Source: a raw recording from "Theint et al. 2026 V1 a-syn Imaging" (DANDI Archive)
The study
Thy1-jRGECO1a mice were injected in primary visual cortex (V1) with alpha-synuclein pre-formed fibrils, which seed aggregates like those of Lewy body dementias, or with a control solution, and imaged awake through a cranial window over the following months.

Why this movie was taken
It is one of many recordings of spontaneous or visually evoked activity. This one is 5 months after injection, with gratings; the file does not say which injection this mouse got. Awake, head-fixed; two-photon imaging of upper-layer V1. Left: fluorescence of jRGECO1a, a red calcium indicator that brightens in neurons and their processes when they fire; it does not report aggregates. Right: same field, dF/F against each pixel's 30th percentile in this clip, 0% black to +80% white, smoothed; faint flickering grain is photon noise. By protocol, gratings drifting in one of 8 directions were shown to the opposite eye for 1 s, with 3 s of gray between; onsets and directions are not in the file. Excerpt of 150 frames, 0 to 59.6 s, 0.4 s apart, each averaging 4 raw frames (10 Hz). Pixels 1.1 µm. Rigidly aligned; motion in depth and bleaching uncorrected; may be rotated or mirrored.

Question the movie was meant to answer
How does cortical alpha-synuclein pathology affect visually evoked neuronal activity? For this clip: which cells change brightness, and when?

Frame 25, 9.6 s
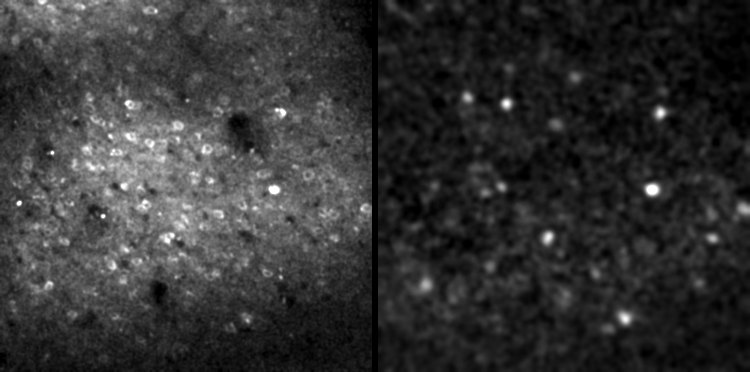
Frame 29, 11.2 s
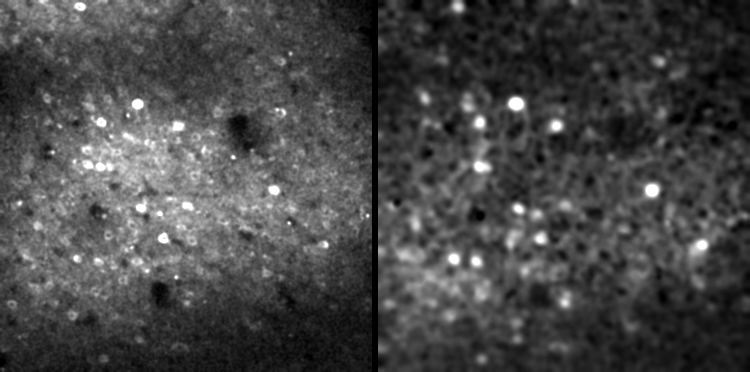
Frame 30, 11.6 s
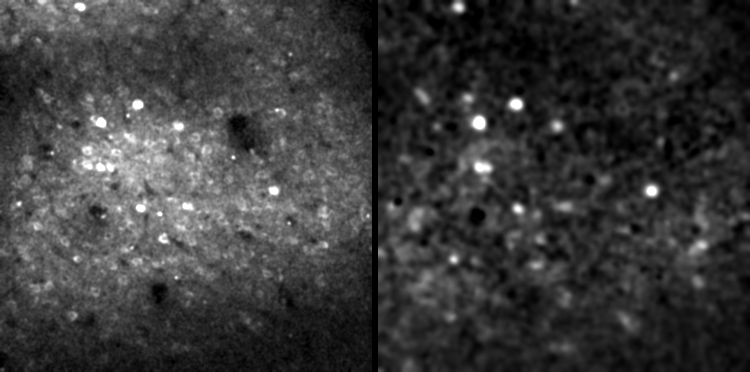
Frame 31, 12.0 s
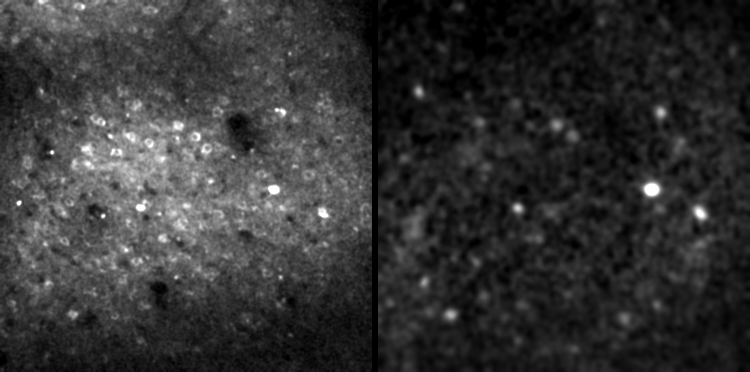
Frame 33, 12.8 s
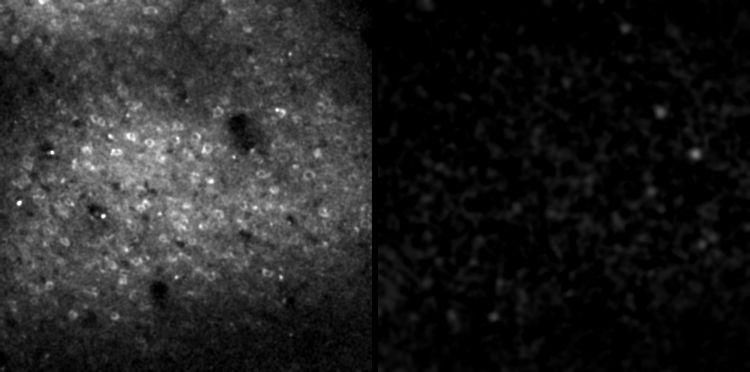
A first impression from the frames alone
The arousal-like surge, the pre-beat ensemble and the tissue motion recur around the same position in the 32 s sequence. The neuron below the vessel rises weakly from 7.6 s and is strong from 9.2 s; it is very bright at 40.0 s, which is 32 s after 8.0 s. In both episodes it leads the two largest neuropil surges and depth shifts (10.0 to 11.6 s and from 41.6 s), which straddle the beats at 10.0 and 42.0 s, the same inferred direction. My notes treated this as arousal separate from the stimulus. It could instead be a delayed response to the preceding grating, a movement linked to one place in a fixed sequence, or anticipation of a repeated order. It could also be coincidence, since only two episodes fit in the clip and the fine timing differs (very bright 0.8 and 2 s before the beat). If stimulus-linked, motion and arousal would contaminate the tuning measured for one direction. If coincidental, this pair could still inflate the 0.36 pattern correlation used as evidence for repeating directions.

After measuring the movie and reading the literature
Paired surges need no grating; link unproven
Two bursts of brain activity with tissue movement, about half a minute apart, look stimulus-timed, but the same neuron and the same kind of tissue shift recur in this mouse before a blank screen, so a passing movement or arousal change is the likelier cause, although two bursts cannot rule out a link to one grating.

First, what is missing: the test that would settle this, later 32 s repeats with running, face or pupil records, cannot be run. The excerpt holds two surges in 60 s.

Biology. Mouse visual cortex changes with the animal's state as well as with what it sees, and movement can shift the tissue in depth. The question was whether surges near 10 and 42 s belong to one place in a repeating eight-direction sequence (32 s).

The surges are real, 2 of 2. The neuron nearly doubles in brightness at 9.2-12.0 and 40.0-42.4 s, before or during the clip's only two depth episodes. Activity-independent spots dim. The neuron is bright before focus degrades, so its rise is not merely a focus effect; some companions at 11.2 s may be.

A grating is not needed. In the same mouse's blank-screen movie, the same cell (patch match 0.98) is active in 6 of 7 depth episodes, and 6 of 7 show the tissue-structure change of the 11.2 s surge. Coupling of other cells to this neuron is conserved (r 0.46; shifted-trace maximum 0.26). Two blank-screen depth intervals are 31-32 s. In the grating clip the neuron and depth traces repeat at 30.4-31.2 s, poorly at 32.0 s, and 5 of 5 other sampled event times have no 32 s partner.

Evidence the other way. With the neuron excluded, the pre-beat pattern of the other cells aligns at 32.0-32.4 s (0.48) and is the best of seven lag-8 pairs, although unrelated pairs reach 0.59. The two grating surges resemble each other (0.58) more than any blank-screen one (best 0.46). Only 1 of 7 blank episodes is a comparable long surge. Episode counts alone do not beat shifted traces (p 0.076 and 0.107); the frame-by-frame correlations do. Chance gives this spacing in 5.6% of draws. I therefore lowered the state-bout reading to 0.75 and left a grating-triggered bout at 0.14.

The inflation worry fails. Eight-cycle similarity is 0.23 over seven pairs and 0.24 over the six without this one; dropping both cycles leaves 0.242, above 5000 of 5000 shuffles. This supports a repeating order in this clip, but not in the other three grating movies tested.

Movement or arousal is inferred, in one mouse. State-linked V1 activity with and without stimuli (PMC5030095) and running-linked depth shifts (PMC7318612) are known; the source paper was unavailable. Nothing general is new. Practical point: mask depth-shifted frames before computing tuning.

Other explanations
1. Bout triggered by one grating direction or place in the sequence: about 14%. For: 2 of 2 bouts in the same inferred slot; pre-beat pattern without the neuron peaks at 32.0-32.4 s, and the 8/40 s pair (0.48) is the best of 7 lag-8 pairs; surge patterns match at 0.58. Against: neuron and depth align at 30.4-31.2 s; similar shift in a blank screen; unrelated cycle pairs reach 0.59.
2. Delayed response to the preceding grating (sensory): about 7%. For: same 32.0-32.4 s alignment. Against: neuron strong onset at 9.2 vs 40.0 s, 1.2 s apart in the 4 s cycle; 5 of 5 sampled other event times lack a counterpart; it surges in blank screen.
3. Anticipation of a learned order: about 2%. For: order seems to repeat. Against: lead varies (0.8 vs 2.0 s); surge without any order.
4. Focus artefact creates the neuron's rise: about 2%. For: match loss coincides. Against: 0.82 and 0.80 with match still 0.89 and 0.91, and 0.54 at 32.4 s with 0.92. Weak companions at 11.2 s (match 0.77) may well be focus effects.
5. Separate claim, the pair inflates the eight-cycle correlation: rejected, 6 of 7 remaining pairs give the same value.

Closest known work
Nearest opened: PMC5030095: layer 2/3 V1 in running mice; 47% of excitatory cells locomotion-responsive with gratings, 28% in darkness. Same: state-linked V1 activity with and without stimuli. Differs: running measured, many mice, GCaMP6f.
PMC7318612 (opened): axial shifts of several microns alter V1 signals during running, and bouts coincide with brightness changes in opposite directions. Differs: synaptic boutons, depth measured.
PMC8643497 (opened): fibril-seeded mice, somatosensory cortex, raised activity at rest and with whisking; no gratings or sequence analysis.
PMC12324519: source paper, not available.
Abstract only: PMC10849505 (sequence timing learned in V1), PMC5946730 (locomotion and vision across V1 cell types).
Left as new: nothing general; only that this pair does not inflate this clip's eight-cycle correlation.

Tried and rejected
Subpixel rigid-shift traces jumped sign (peak-fit bias) and were not used.
Shared ~15-16 s arousal rhythm: autocorrelation -0.15 to 0.14 at 15.2-16 s, dropped.
Lag-8 test elsewhere: blank-screen 0.09 at best of ten phases, other grating mice 0.08 or less. So the fixed-order inference holds in 1 of 4 grating movies; single-phase p values elsewhere fall to below 0.005 uncorrected, one in the blank-screen movie, so small p alone is weak.
The first reader's 0.36 was not reproduced exactly; mine is 0.04-0.30 mean-removed, 0.28-0.58 otherwise.
'Neuron always leads' rejected as general: in the blank-screen movie it is simultaneous in 3 of 7 depth episodes, later in 1, earlier in 3 (one of those by 3.2 s, doubtful).
My earlier count of 5 blank depth episodes (frames not re-registered) became 7 after registration.
Pixel averaging or excerpting: 4-frame averaging blurs onsets by 0.4 s, less than the 0.8-1.6 s mismatch; it cannot make a 31 s recurrence. The per-clip baseline and 8-bit clipping affect amplitude, not timing. Excerpting leaves just one 32 s repeat, the main limit.

